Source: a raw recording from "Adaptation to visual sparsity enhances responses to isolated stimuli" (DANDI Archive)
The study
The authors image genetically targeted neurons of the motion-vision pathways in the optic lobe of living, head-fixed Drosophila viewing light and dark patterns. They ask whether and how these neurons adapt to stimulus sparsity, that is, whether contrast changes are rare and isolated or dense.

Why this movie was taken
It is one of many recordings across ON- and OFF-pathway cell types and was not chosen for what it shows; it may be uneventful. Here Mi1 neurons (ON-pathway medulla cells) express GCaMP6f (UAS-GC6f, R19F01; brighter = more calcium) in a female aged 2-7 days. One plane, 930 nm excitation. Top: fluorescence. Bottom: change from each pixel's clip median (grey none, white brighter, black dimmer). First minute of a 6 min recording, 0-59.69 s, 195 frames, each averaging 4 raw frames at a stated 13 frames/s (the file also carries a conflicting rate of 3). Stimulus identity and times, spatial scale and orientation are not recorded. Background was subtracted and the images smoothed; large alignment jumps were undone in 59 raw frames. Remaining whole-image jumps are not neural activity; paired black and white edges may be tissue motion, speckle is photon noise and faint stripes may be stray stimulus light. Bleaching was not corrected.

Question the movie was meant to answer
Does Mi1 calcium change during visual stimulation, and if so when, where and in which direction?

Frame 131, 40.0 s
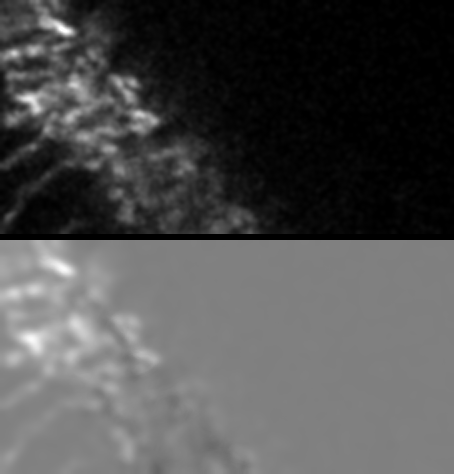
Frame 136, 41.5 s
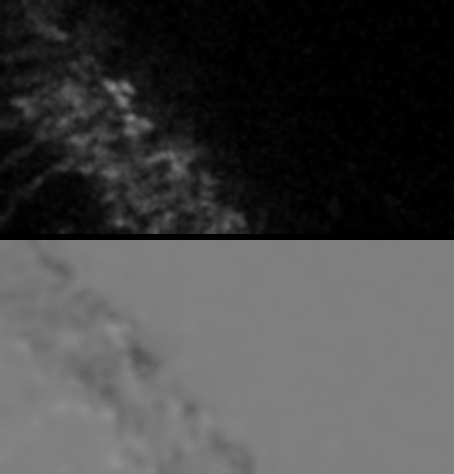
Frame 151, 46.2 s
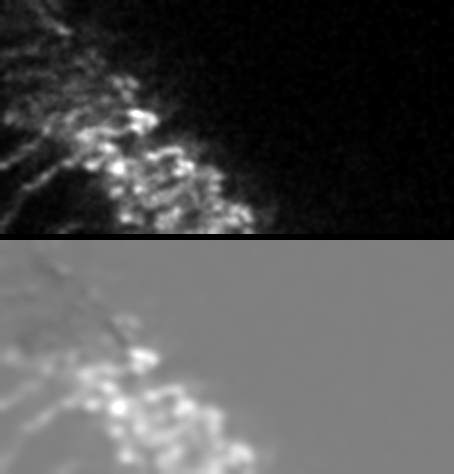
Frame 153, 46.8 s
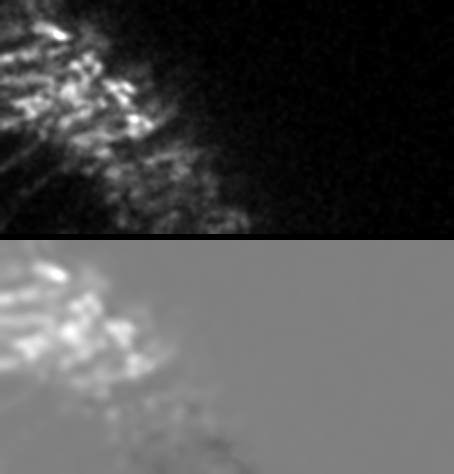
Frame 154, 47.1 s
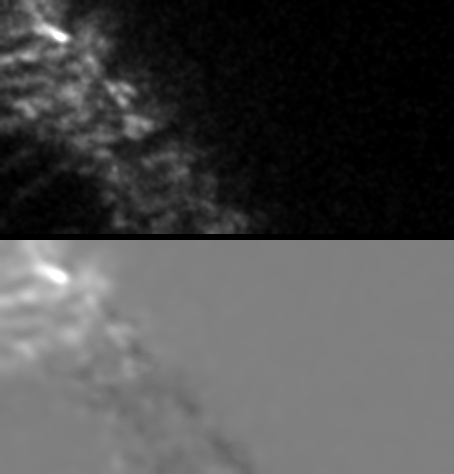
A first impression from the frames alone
Individual axon shafts light up one after another as the wave passes. At 45.8 s the shaft nearer the farther columns is already bright while the shaft nearer the original end is weak. At 46.2 s both are bright, and by 46.8 s both have faded although the end arbors are at their brightest. The shafts follow the order of the wave. Light spilling from the whole band, or a focus change, would brighten them together. At 51.1 s the shaft nearer the end is stronger, and at 52.6 and 57.8 s the other is, so they also separate outside waves. This suggests calcium entry or spread in single Mi1 axons, which is known to be possible for graded-potential neurons but is not established here.

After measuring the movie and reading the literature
Single fly nerve fibres follow passing activity waves
In one living fly, two thin fibres in the visual system brightened one after the other as activity swept past, and their order switched when the sweep reversed, as expected if each fibre serves its own patch of the visual map.

Mi1 cells repeat once per visual column, so anything sweeping across the fly's view should light neighbours in turn. The question is whether two thin neurites leaving the band do this singly, and whether that reveals how calcium enters or spreads in an axon.

What could not be tested comes first. The file has no stimulus times, red marker or single-cell label, and each frame lasts 0.31 s. The cause of the sweep, the identity of the neurites and conduction are therefore untested.

The sequence itself is there. With local background removed, the lower shaft reaches 2.4 then 3.7 times its median at 45.5 and 45.8 s while the upper stays flat; both are bright at 46.2 s, and both have largely fallen by 46.8 s as the end arbors peak.

The strongest evidence is the order. The lower shaft leads by 0.38 s at 46 s; the upper leads by 0.29 s at 56 s, when the sweep runs the other way. The 26 s wave agrees weakly (0.16 s, 2 SD). The 39 s wave shows no order, with two of its frames degraded by motion. That is 3 of 4 waves, 2 clearly, from two shafts in one fly.

Between waves the shafts are uncorrelated (r = 0.02). Windows farther into the band favour the upper shaft's own arbor beyond chance; for the lower shaft the interval just includes zero. In two other Mi1 flies, 7 of 9 shafts best match a band position nearest their own end (permutation p = 0.042 and 0.008). Wave order was not tested there.

One measurement cuts against a simple map reading. Within the lower shaft the far end leads the near end by 0.20 s and 0.26 s in two waves of opposite direction, not clearly in the other two. The upper shaft shows no such lead, and 7 of 9 shafts in the other Mi1 flies peak at zero lag. Calcium timing of the shaft's own could do this; so could two neurites traced as one, or slow spill from the band. It does not establish entry or spread.

Could processing produce the result? Averaging four raw frames blurs onsets but cannot by itself switch the order between sweeps; smoothing and two-fold enlargement spread arbor light into shaft ends; undone alignment jumps affected early frames, which were excluded. One plane cannot exclude small depth shifts or crossing neurites, and the stated frame rate conflicts with another, so times in seconds are provisional though order is not.

The nearest paper opened images Mi1 axon terminals cell by cell. What remains is shaft timing in one fly: an expected, modest case of retinotopy. The source abstract does not mention it; the full paper was not found.

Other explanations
1. Light spill, about 3% as the whole cause: predicts shafts following total band brightness. Against: modest flanks and A-B quiet r 0.02. For: it likely contaminates the band end of each shaft, and could delay B's near end.

2. Focus change or tissue motion, about 5%: about 3 px lateral shift at frame 150, texture correlation 0.75-0.96 in frames 147-156. Would not readily switch order with sweep direction; spoils the 39 s wave. Small depth shifts are not excluded.

3. Calcium entering or spreading within one neurite with its own timing, about 8%, can coexist with the main reading. For: B's far end leads in 2 of 4 waves beyond noise and in both sweep directions, and in quiet frames the near end matches better one frame later (0.37) than earlier (0.25), though lag 0 is best (0.45). Against: none in A (0 of 4 waves), and 7 of 9 shafts in the other Mi1 flies peak at zero lag, the other two being undecided. Shaft-arbor lag has no constant sign. Two neurites in shaft B, or slow spill near the band, explain it as well.

4. Intrinsic wave rather than stimulus, about 5%: not excluded without stimulus times; sweeps both ways favour a stimulus.

5. Another cell type labelled by R19F01: would change the name only.

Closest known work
Nearest: PMC13211874 (opened, passages): Mi1 axon terminals imaged cell by cell, with calcium responses and spatiotemporal receptive fields. Same: local Mi1 calcium. Differs: terminals, not connecting shafts timed in a sweep. Left as new: only the shaft timing in one fly, and the far-first timing in one shaft, which is unexplained.

PMC6823504 (opened, passages): Mi1 dendritic arbors, voltage indicator, about 13 Hz frames; no shafts.
PMC6079023 (opened, passages): abstract reports Mi1 calcium falling in layers 8-10 on L1 activation; not retinotopic.
PMC7069908 (opened, passages): review; Mi1 is a fast band-pass T4 input; CT1 terminals are retinotopic compartments.
PMC8371135 (opened, passages): local receptive fields of single Tm axon terminals with GCaMP6f; OFF cells.

Literature coverage is partial: openly licensed papers, title and abstract search.

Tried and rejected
- Frames 1-82: rejected for shaft traces because of alignment jumps; earlier waves are therefore not counted.
- Conduction: my first draft said shaft B's far end led only at 46 s. That was wrong: a check shows it ahead in 3 of 4 waves. Rerun with noise, it is beyond noise in 2. Kept as a lead, not a result.
- Flank subtraction as the cause of that lag: without subtraction it remains (26 s -0.17, 46 s -0.25).
- Lag of shaft behind arbor: A -0.27, +0.17, -0.15, 0.00 s; B -0.06, +0.28, -0.16, +0.14 s; no constant sign.
- Tm2 shafts c and d: weak or mistraced. Tm1: too dim.
- Source paper: not found.

